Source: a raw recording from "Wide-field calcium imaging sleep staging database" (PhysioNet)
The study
A collection of widefield GCaMP calcium recordings from 12 mice, taken at 16.81 Hz and scored by the authors in 10 s epochs as wake, NREM sleep, REM sleep or artefact. As the database name says, it was assembled for sleep staging.

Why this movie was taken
It is one recording of many, from mouse Ms4. The minute was picked to include a change of state if there was one, not for anything visible. The authors' scores for successive 10 s epochs are NREM, NREM, NREM, awake, NREM, NREM. One panel shows the whole dorsal cortex, front apparently up; outside the brain is black. Grey level reports GCaMP signal: mid-grey is baseline, white +0.9%, black -0.9%, one contrast throughout. The 504 frames cover 0 to 60 s, each the mean of 2 (about 0.12 s per frame). Images are enlarged 4-fold; scale and GCaMP line are not given. Single cells are not resolved. The whole-brain mean appears to have been removed, so shared slow waves are hidden and regions can look opposed. No stimulus is mentioned.

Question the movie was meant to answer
How is calcium activity patterned over the dorsal cortex, and does the pattern differ between epochs scored as NREM sleep and as awake?

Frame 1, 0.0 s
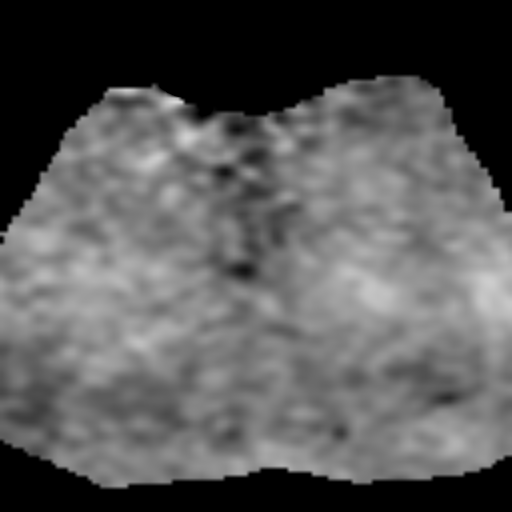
This is the dorsal cortex of a living mouse, both hemispheres side by side: frontal and motor areas toward the front, somatosensory cortex behind and lateral to them, visual cortex at the back, and cingulate and retrosplenial cortex along the midline. When neurons fire, calcium enters through voltage-gated channels and brightens GCaMP, so each patch reports the pooled activity of many cell bodies and processes, smoothed by the sensor's kinetics. Callosal fibres and shared thalamic input normally make matching areas of the two hemispheres rise and fall together. In NREM sleep, other work shows thalamocortical networks alternating between active and silent states, often as slow waves travelling over the cortex; arousal breaks these up through cholinergic and noradrenergic input. The recording asks whether the regional pattern differs between the two states.

The mouse is scored as NREM now. Activity is close to baseline nearly everywhere, with a modest, roughly bilateral rise in middle and lateral cortex, probably somatosensory and parietal, and a dip in posterolateral cortex, probably visual. With the whole-brain mean removed, that dip means less active than average, not necessarily silent. The small dark spots along the anterior midline are probably vessels or noise. One frame cannot show a slow wave or confirm sleep.

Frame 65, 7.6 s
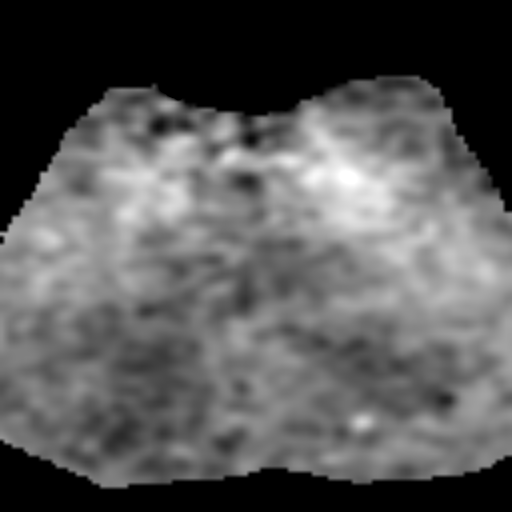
The sleeping cortex is passing through brief, largely mirror-image patterns of activity. A patch in each hemisphere, probably hindlimb/trunk somatosensory or adjoining parietal cortex, begins to rise at about 1.5 s and peaks near +0.8% on both sides from 2.0 to 2.5 s. It is gone by about 3.5 s in one hemisphere but lingers weakly past 4 s in the other. With no stimulus mentioned, this is probably a spontaneous burst, with many neurons firing together and callosal or shared thalamic input coupling the two sides.

The balance then shifts forward. Frontal and motor cortex becomes active on both sides within about 0.2 s at 4.5 s, more strongly in one hemisphere. It then waxes and wanes in separate episodes, weakening at 5.2 s and again near 7.3 s, so these networks turn on repeatedly rather than holding steady. Posterior cortex, probably visual and neighbouring parietal areas, is below average through most of this time, while the retrosplenial midline stays nearer baseline. Visual cortex in one hemisphere interrupts its low with a burst of about 0.2 s at 6.5 s that its partner does not share. Removal of the mean could exaggerate the front-back opposition, so the posterior neurons need not be silent.

The sequence could reflect local NREM active periods in different networks. The frontal rise follows the parietal burst after more than a second, which does not look like one wave travelling forward.

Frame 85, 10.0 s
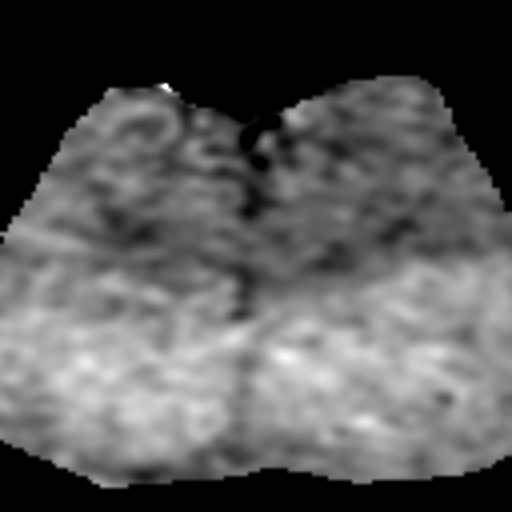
The sleeping cortex loses its frontal bias and, by 10.0 s, shows the opposite balance. Frontal and motor activity collapses on both sides at about 8.5 s. As it does, visual cortex in one hemisphere fires in short bursts, at 8.6 and again at 8.9-9.0 s, while its partner stays near average. One hemisphere's visual network can therefore become active with little callosal spread. An anterolateral sensorimotor patch, also mainly on one side, lights up briefly at 8.8 s. The front-active pattern ends as neurons fire less together and calcium is cleared, not with a wave seen moving backward.

The posterior active period then builds over about half a second. Parietal cortex begins to lift on one side at 9.4 s, and visual and parietal cortex are active on both sides by 9.9-10.0 s as the front falls. A joint active period in NREM could do this, with mean removal deepening the frontal fall. The retrosplenial midline does not join at 10.0 s. However, the border runs almost straight across both hemispheres, and dark, vessel-like lines sharpen along the midline, so brief brain movement, blood volume or uneven illumination may contribute. The score stays NREM across this point, so it is not evidence of waking.

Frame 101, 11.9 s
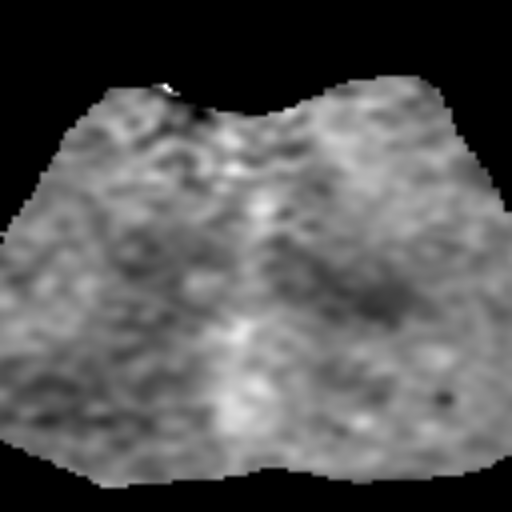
The posterior active period lasts about 1.6 s in the sleeping cortex, then narrows to the midline. The dark midline lines are gone by 10.4 s while parietal and anterior visual cortex stay active on both sides. Brief movement therefore cannot easily explain the whole posterior rise, although it may have sharpened its onset. Posterolateral visual cortex drops out early in one hemisphere only, so even neighbouring visual areas and matching callosal partners can separate.

From 11.0 to 11.6 s, medial frontal or cingulate cortex rises relative to lateral frontal cortex. The posterior band then fades quickly, and by 11.9 s the lateral frontal deficit has lifted, retrosplenial cortex remains active, and probable somatosensory cortex dips on both sides, unequally. Cingulate and retrosplenial areas are interconnected, so this may be a medial network outlasting its neighbours. Blood-volume changes in the overlying sagittal sinus could contribute, especially to the brief anterior flash at 11.6 s. The score remains NREM.

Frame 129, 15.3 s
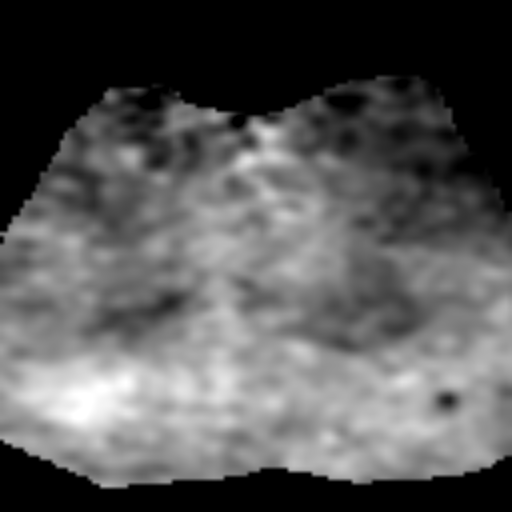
The sleeping cortex keeps its retrosplenial midline relatively active while the areas around it switch within about half a second. The retrosplenial signal lasts through 14.7 s and at times spreads beyond the midline, which favours cortical activity over sinus blood volume alone. Probable somatosensory cortex dips strongly in one hemisphere at 12.5 s and recovers by 13.0 s. The other hemisphere's dip sharpens at 13.6 s, and both sides are low from 14.2 s. These may be local NREM silent periods, only loosely coupled across the callosum.

Frontal and motor cortex rises briefly at 14.2 s, more on one side, and is back near average by 14.7 s. By 15.3 s the balance has reversed again: posterior cortex rises on both sides, strongest in one visual area, while lateral frontal cortex falls and medial frontal cortex is spared. This resembles the posterior active period at 10.0 s, but its unequal, patchy form looks less like a simple illumination change. Mean removal probably deepens the frontal fall. The score is still NREM.

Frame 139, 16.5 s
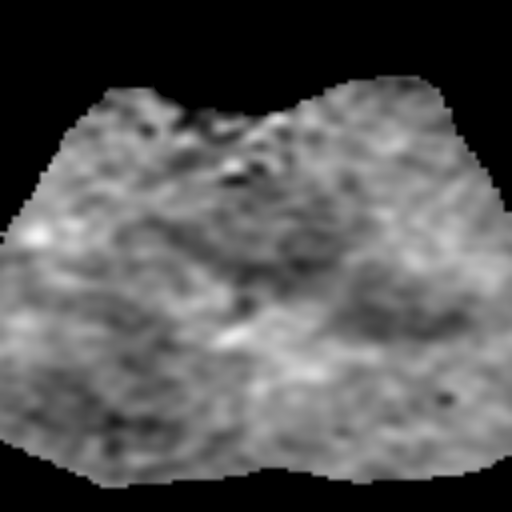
The sleeping cortex ends its posterior active period quickly and then turns the balance inside out, from medial to lateral. Visual cortex had risen on both sides, about twice as far in one hemisphere, and that burst has mostly faded by 15.6 s. The same area is back at average by 15.8 s and dips below it at about 16.3 s, while its partner stays near average. A local active period followed by a silent one, as known in NREM, would fit, although mean removal prevents proof of silence.

Lateral frontal cortex recovers as the visual burst fades, passing average by 15.8 s. Its deficit therefore follows the burst nearly in step and could be largely a product of mean removal rather than separate silence. The deficit is strongest far laterally and spares medial frontal cortex, so the pattern still has a regional shape of its own. Medial frontal and motor cortex then loses its advantage and is low by 16.5 s, while lateral cortex, probably somatosensory, is relatively active on both sides.

Paired dips in probable somatosensory-parietal cortex persist through 16.2 s, consistent with callosal or thalamic coupling, but by 16.5 s one side is clearly deeper. Retrosplenial cortex stays relatively active, though its narrow bright streak may be a vessel.

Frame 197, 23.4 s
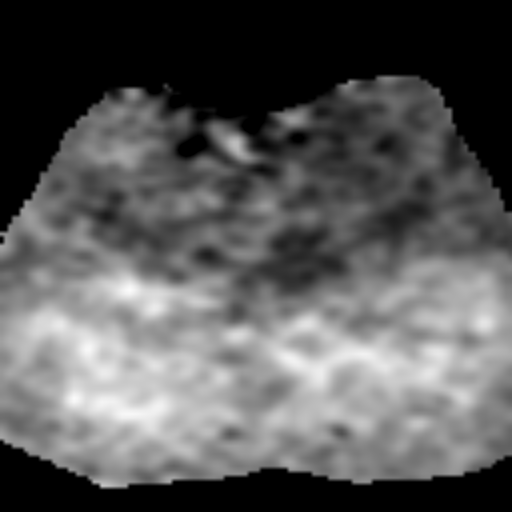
The sleeping cortex keeps returning to a posterior active period, but recruits different areas each time. At 17.5-17.7 s visual cortex is active on both sides for only about 0.3 s while lateral frontal cortex is low. Through 17-20 s probable somatosensory cortex stays low mainly in one hemisphere, its partner dipping only slightly, so this is a poorly paired deficit. Visual cortex on that same side bursts strongly at 19.7-19.8 s, its partner less than half as much.

The low region then reverses. From about 20.2 to 21.3 s a bilateral somatosensory-parietal band is active together, near +0.5% on one side and +0.4% on the other, while visual cortex in one hemisphere drops sharply and its partner stays near average. Synchronous firing paired by callosal or thalamic input after a local low would fit. The band contains fine, branching streaks much like those in the posterior period at 10-11 s, so vessels imprint on the signal even when cortex drives it. At 22.2 s activity favours the midline from cingulate to retrosplenial cortex, perhaps a medial network, though sagittal sinus blood volume could contribute.

From about 23.1 s posterior cortex is strongly active again on both sides, now including posterior somatosensory areas, and medial frontal cortex is no longer spared. Such irregular recurrence would fit spontaneous NREM active periods, but mean removal probably deepens the frontal deficit. The score is still NREM.

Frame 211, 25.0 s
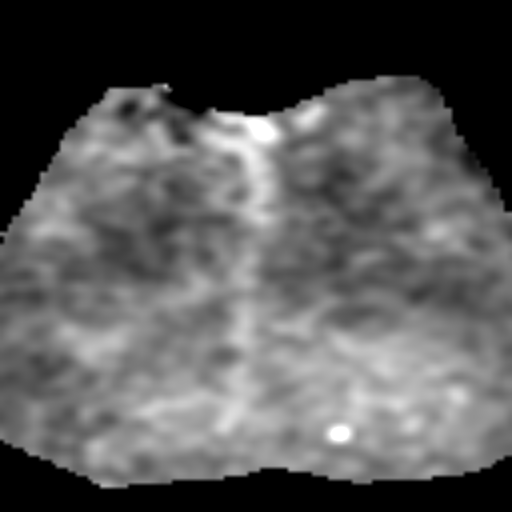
The sleeping cortex sustains its posterior active period by reigniting part of it, then lets it go. Parietal cortex in one hemisphere peaks at 23.6 s, weakens by 24.2 s and peaks again at 24.4 s. Its partner joins clearly only the second time, while neighbouring anterior visual or parietal cortex on that partner side stays active throughout. Two bursts about 0.8 s apart would fit NREM slow-wave timing, but two are not a rhythm. Posterolateral visual cortex in one hemisphere swings from strongly active to below average within about 0.4 s, by 23.8 s, and its callosal partner dips only half as far.

Paired dips in probable motor-somatosensory cortex deepen at 24.1-24.2 s while lateral frontal cortex recovers, so they are not simply a uniform frontal deficit from mean removal. By 24.8 s the parietal burst has collapsed, leaving visual activity mainly in the other hemisphere.

Two small points in posterior cortex switch from dark to bright during this burst, the clearer one within about 0.3 s at 23.7 s, and stay bright. Neurons would not hold so sharp a step, so this is probably debris, optics or slight surface movement, and it does not change the broad pattern.

The thin midline line at 25.0 s, continuous from front to back and forking anteriorly, looks like the sagittal sinus and its tributaries. Blood volume or slight movement is therefore likelier than a medial network, which also weakens that reading at 22.2 s. The score is still NREM.

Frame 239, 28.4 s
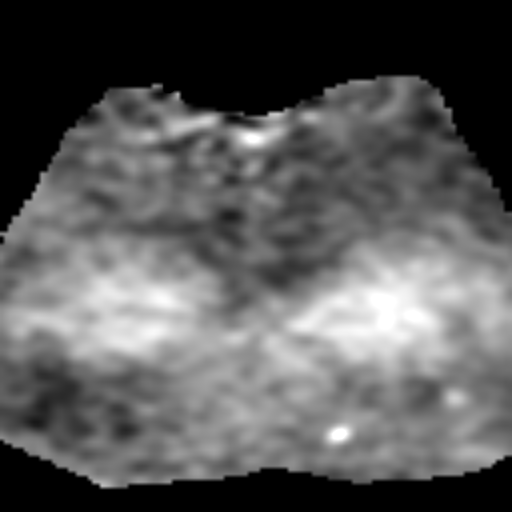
The sleeping cortex goes from a weak parietal active period through a patchy interval to a strong, nearly mirror-image burst. Probable somatosensory-parietal cortex is active on both sides at 25.6 s but fades by 26.1 s, when paired dips appear just in front, probably in motor-somatosensory cortex. Activity then sits in far lateral cortex on both sides at 26.7 and 27.3 s, with one frontal patch lacking an equal partner, while medial parietal cortex is low.

That low zone recovers by 27.8 s and bursts by 28.4 s, most strongly in the hemisphere where it had been lowest. A local silent period followed by synchronous firing, as known in NREM, would fit, with callosal or thalamic input pairing the sides.

Posterolateral visual cortex in one hemisphere dips at both 25.6 and 28.4 s. Mean removal would lower both sides equally, so this asymmetry is probably local. The frontal deficit may be exaggerated by it. The score is still NREM.

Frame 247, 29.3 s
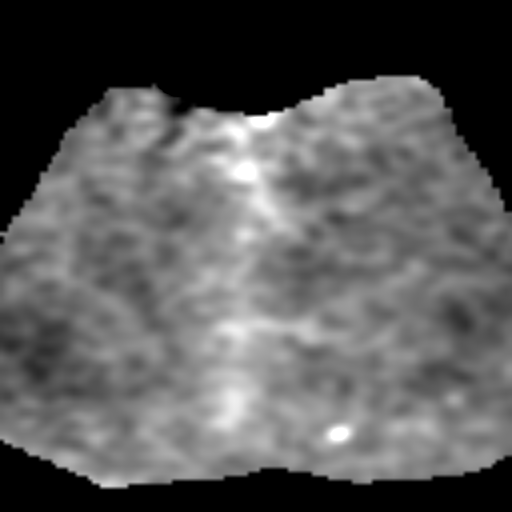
The sleeping cortex lets its paired parietal burst die away as relative activity shifts to the midline. Probable somatosensory-parietal cortex weakens sharply on both sides by 28.7 s, lingers to 28.9 s and is near or below average by 29.2 s, as synchronous firing wanes and calcium clears. Meanwhile the anterior midline rises within about 0.1 s at 28.6 s, and retrosplenial cortex climbs more gradually to join it by 29.0 s. The front stays bright but flickers between samples, so its lower value at 29.3 s is not evidence of a fade.

This order would fit cingulate activity recruiting retrosplenial cortex. It would also fit a change in the sagittal sinus, which lies above both. Less blood absorbs less light, and in other mice cortical blood volume falls quickly when NREM gives way to waking (PMC7758068). The narrow branches at 29.3 s look like vessels, which favours a vascular or movement contribution.

Paired motor-somatosensory dips flank the midline at 28.9 and 29.0 s, then lift. The one-sided posterolateral dip persists to 29.0 s; by 29.3 s low activity lies farther forward in lateral cortex on both sides. The epoch is still scored NREM, but a 10 s score cannot time an arousal, so this midline change could be early arousal or part of NREM.

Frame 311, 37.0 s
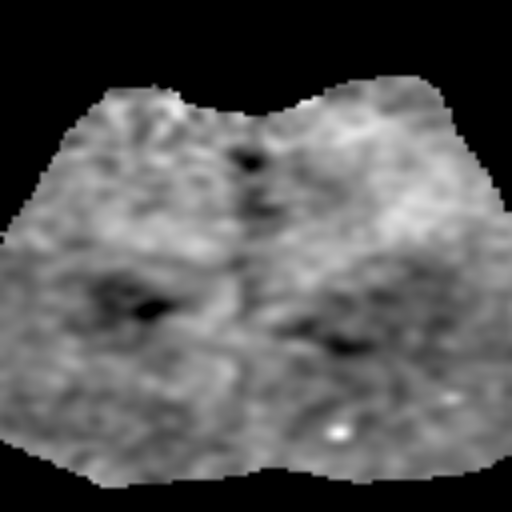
The cortex crosses into the epoch scored awake with its strongest regional reversal so far, and the change begins before the scored boundary. From about 29.4 s the probable parietal-somatosensory area that had been bursting falls in one hemisphere, reaching -0.7% by 29.8 s and holding near -0.8% to 31.8 s, with far lateral cortex low on both sides to about 31 s. The bright midline shrinks to a retrosplenial remnant by 30.7 s and is gone by about 32 s. Medial sensorimotor cortex rises just in front of the deficit.

The deficit lifts for about a second at 32.2-33 s, when parietal cortex in the other hemisphere is briefly active, then returns by 33.4-33.8 s. It stays deep through 37.0 s with a shallower, more medial partner. These lows last several seconds, longer than most NREM events before them. In other mice motor cortex is relatively more active in waking and somatosensory cortex in NREM (PMC9653484), and facial movement raises motor and somatosensory activity, so arousal through noradrenergic and cholinergic input would fit the anterolateral and frontal rise. No behaviour is shown.

The posterior low resembles NREM near 6-7 s, so it is not unique to waking, and mean removal may exaggerate it. Fine vessel-like streaks that were bright in the earlier posterior bursts are now dark. Local blood-volume change or movement, superimposed on the neural shift, could explain that reversal.

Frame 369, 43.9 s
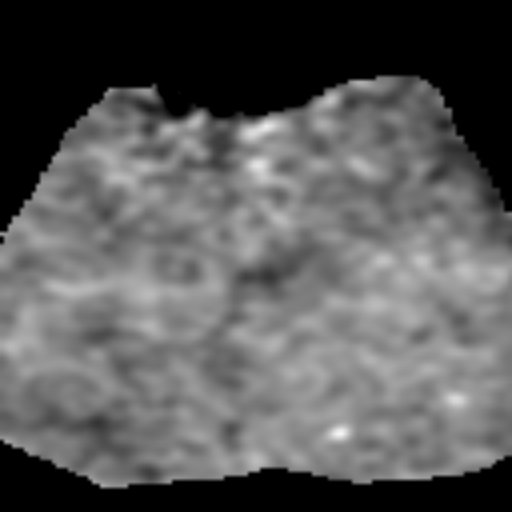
The cortex flattens out across the scored return from waking to NREM, then produces a strong frontal active period. The paired parietal-somatosensory deficits weaken by 37.5-38 s and nearly vanish by 40.4 s. Uncorrelated local firing, as in aroused cortex, could look this flat, but so could activity shared by all areas and lost with the mean.

From 41.3 to 42.1 s, now scored NREM, frontal and medial sensorimotor neurons are strongly active on both sides while probable somatosensory-parietal cortex dips. This would fit synchronous NREM firing coupled by callosal or thalamic input. The map closely matches both the frontal episodes of NREM at 5-7 s and the forward bias of waking at 34-37 s, so it does not identify the state. Mean removal may deepen the dips, and their vessel-like streaks suggest some blood-volume contribution.

The frontal activity is gone by 42.7 s. Visual cortex then rises in one hemisphere at 42.6-42.7 s, and its partner peaks about half a second later, at 43.1 s, as the first has faded. The two sides can thus take turns rather than fire together. Most regional contrast in lateral cortex has faded by 43.9 s. The two steady posterior spots, which had switched on at 23.7 s, persist through both states, so are probably not neural.

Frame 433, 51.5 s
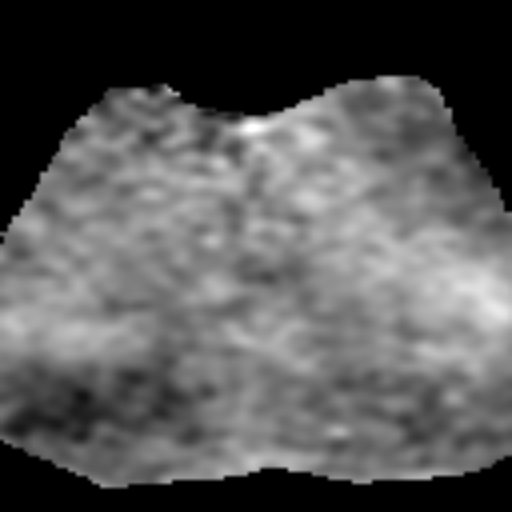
The cortex, scored NREM throughout, regains local contrast in brief visual events that are much larger in one hemisphere. Probable somatosensory cortex dips on both sides at 45.2 s, more in one hemisphere. At 46.3-46.4 s one visual area is strongly active for about 0.3 s while its partner stays near average. The active area is below average by 46.7 s, deepest at 47.1 s, and back near average by about 47.9 s. A local active period followed by a silent one would fit, as at 15-16 s. In rodents a dense band of callosal cells and fibres lies at the lateral border of primary visual cortex, with sparser ones across the rest (PMC4144898), which may help explain the weak pairing.

Visual cortex then swings faster. It is active on both sides at 51.2 s, about twice as strongly in the first hemisphere, and by 51.4-51.5 s it is deeply low there and moderately low in its partner. Here the two sides move together with unequal size, so the asymmetry is partly one of amplitude rather than full independence. Lateral, probably somatosensory, cortex stays active on both sides across this swing.

Small parietal dips recur in nearly fixed places, most clearly at 49.0 and 50.2 s, so vessels probably contribute. The anterior midline brightness around 45.2 s lasts nearly 2 s, from 43.9 to 45.7 s, too long for a brief flash, and is probably vascular.

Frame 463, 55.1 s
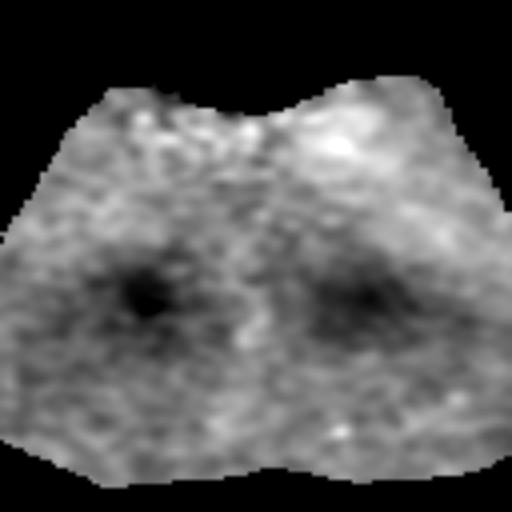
The cortex, still scored NREM, alternates between regional contrast and weaker patterns, with paired dips in probable somatosensory-parietal cortex appearing three times. Visual cortex in one hemisphere is low at 52.0-52.1 s, returns to average at 52.3-52.4 s, falls again by 52.9 s and bursts with its partner at 53.2 s. Synchronous firing after a local silent period would fit, and it shows that the weak visual pairing noted before is not fixed.

The first strong dips come at 52.3-52.4 s on both sides, with the partner visual area mildly active. They weaken, then deepen again at 53.1-53.3 s during the bilateral visual rise, about 0.8 s later, which would fit slow-wave timing without proving a rhythm. Contrast is weak at 54.5 s, though one hemisphere still holds a modest low, and the dips peak again at 55.0 s as frontal cortex rises, more in one hemisphere, much as at 41.6 s. The same parietal neurons thus fall quiet relative to different active partners, perhaps in local silent periods coupled across the callosum or through the thalamus. Mean removal may deepen these dips. Such rapid changes are difficult for slow blood-volume shifts alone, although the compact core that lingers on one side looks partly vascular.

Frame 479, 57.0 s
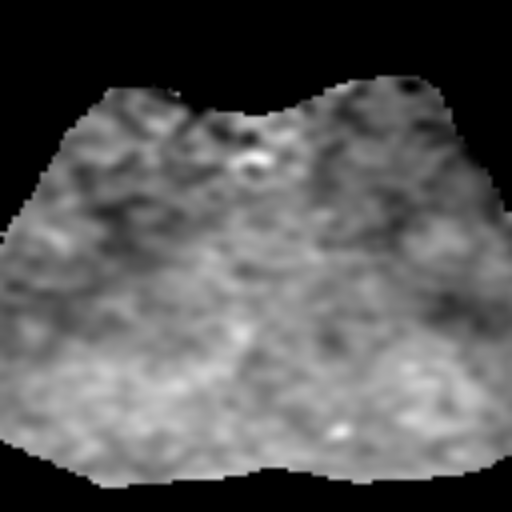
The cortex, still scored NREM, renews the parietal-somatosensory dips, then moves through a lateral frontal active period to a posterior one. The dip lifts by 55.4 s in one hemisphere only, as medial sensorimotor cortex just in front rises on both sides. In the other hemisphere it merely shallows, keeping a compact core. Both sides are low again at 55.6-55.7 s. The recurrence after about 0.6 s in the first hemisphere would fit local silent periods at slow-wave timing, loosely paired through callosal or thalamic input, but is no proof of rhythm. A vessel may contribute to the core that stays in nearly the same place.

After near-flatness at 56.1 s, lateral frontal and anterolateral sensorimotor cortex is active from about 56.2 to 56.7 s, more strongly in one hemisphere, while medial sensorimotor cortex drops on both sides. By 56.9-57.0 s the frontal activity has collapsed and visual cortex is active bilaterally, with weak lateral patches remaining. Mean removal probably deepens these opposing lows. The anterior midline spot may be vascular or edge movement.

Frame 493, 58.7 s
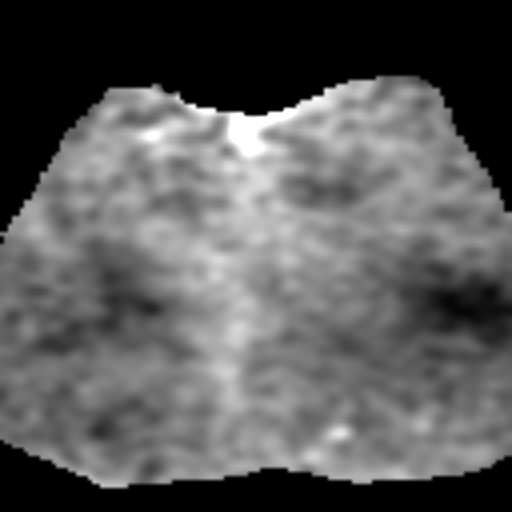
The cortex, still scored NREM, moves its posterior active period forward and then gives way to a midline signal and lateral deficits. Visual cortex, active on both sides at 57.0 s, yields to parietal and medial cortex by 57.3 s. By 57.6 s visual cortex is slightly low while parietal-somatosensory patches remain, stronger in one hemisphere. This order would fit a back-to-front NREM wave, but separate areas firing in turn could look the same. The parietal activity lingers to 58.1 s and fades by 58.4 s, as the lateral frontal deficit lifts.

The anterior midline is very bright at 57.6 s, weaker at 57.9 s and bright again from 58.1 s. Its intensity at the brain's edge suggests sinus blood volume or movement, although the broader band reaching retrosplenial cortex may include medial network activity.

By 58.7 s lateral, probably somatosensory, cortex is deeply low in one hemisphere, where a weaker low had persisted. The opposite dip is shallower and lies more medially, so these are not clean callosal partners.

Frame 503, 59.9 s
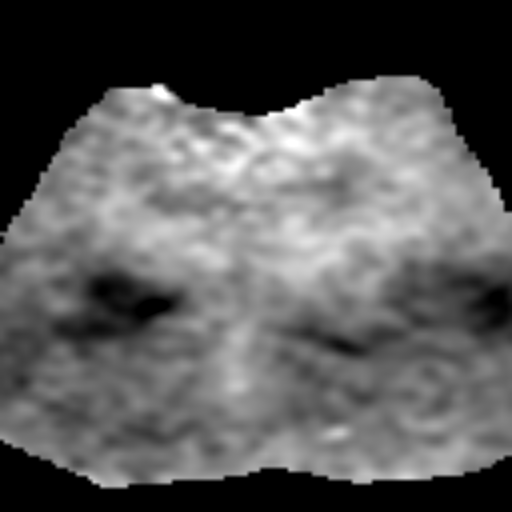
The cortex, still scored NREM, settles into a forward-biased pattern as the parietal-somatosensory deficits build. The shallower dip of 58.7 s deepens from 59.0 s into a compact low near -0.7%, while its opposite far lateral low narrows toward the brain's edge. A thin medial parietal low appears in that second hemisphere from 59.0 s and sharpens, so the two sides remain imperfectly matched. Medial sensorimotor cortex just in front rises on both sides, most clearly at 59.6 s, probably through callosal or thalamic coupling, and the retrosplenial midline stays slightly active.

This pattern is almost identical to the one that opened the awake epoch at 30-32 s, and it arrives by the same steps: a paired parietal burst, a bright midline, then parietal and lateral lows about a second later. A brief arousal inside an epoch scored NREM could explain this. Local silent periods beside active sensorimotor networks could too, with mean removal deepening the lows. No behaviour or electrical recording is shown to choose between them. The gradual build and recurring streaks also suit blood volume or movement.

The map therefore does not separate the two states by their scores here, and shared slow waves that might are hidden.

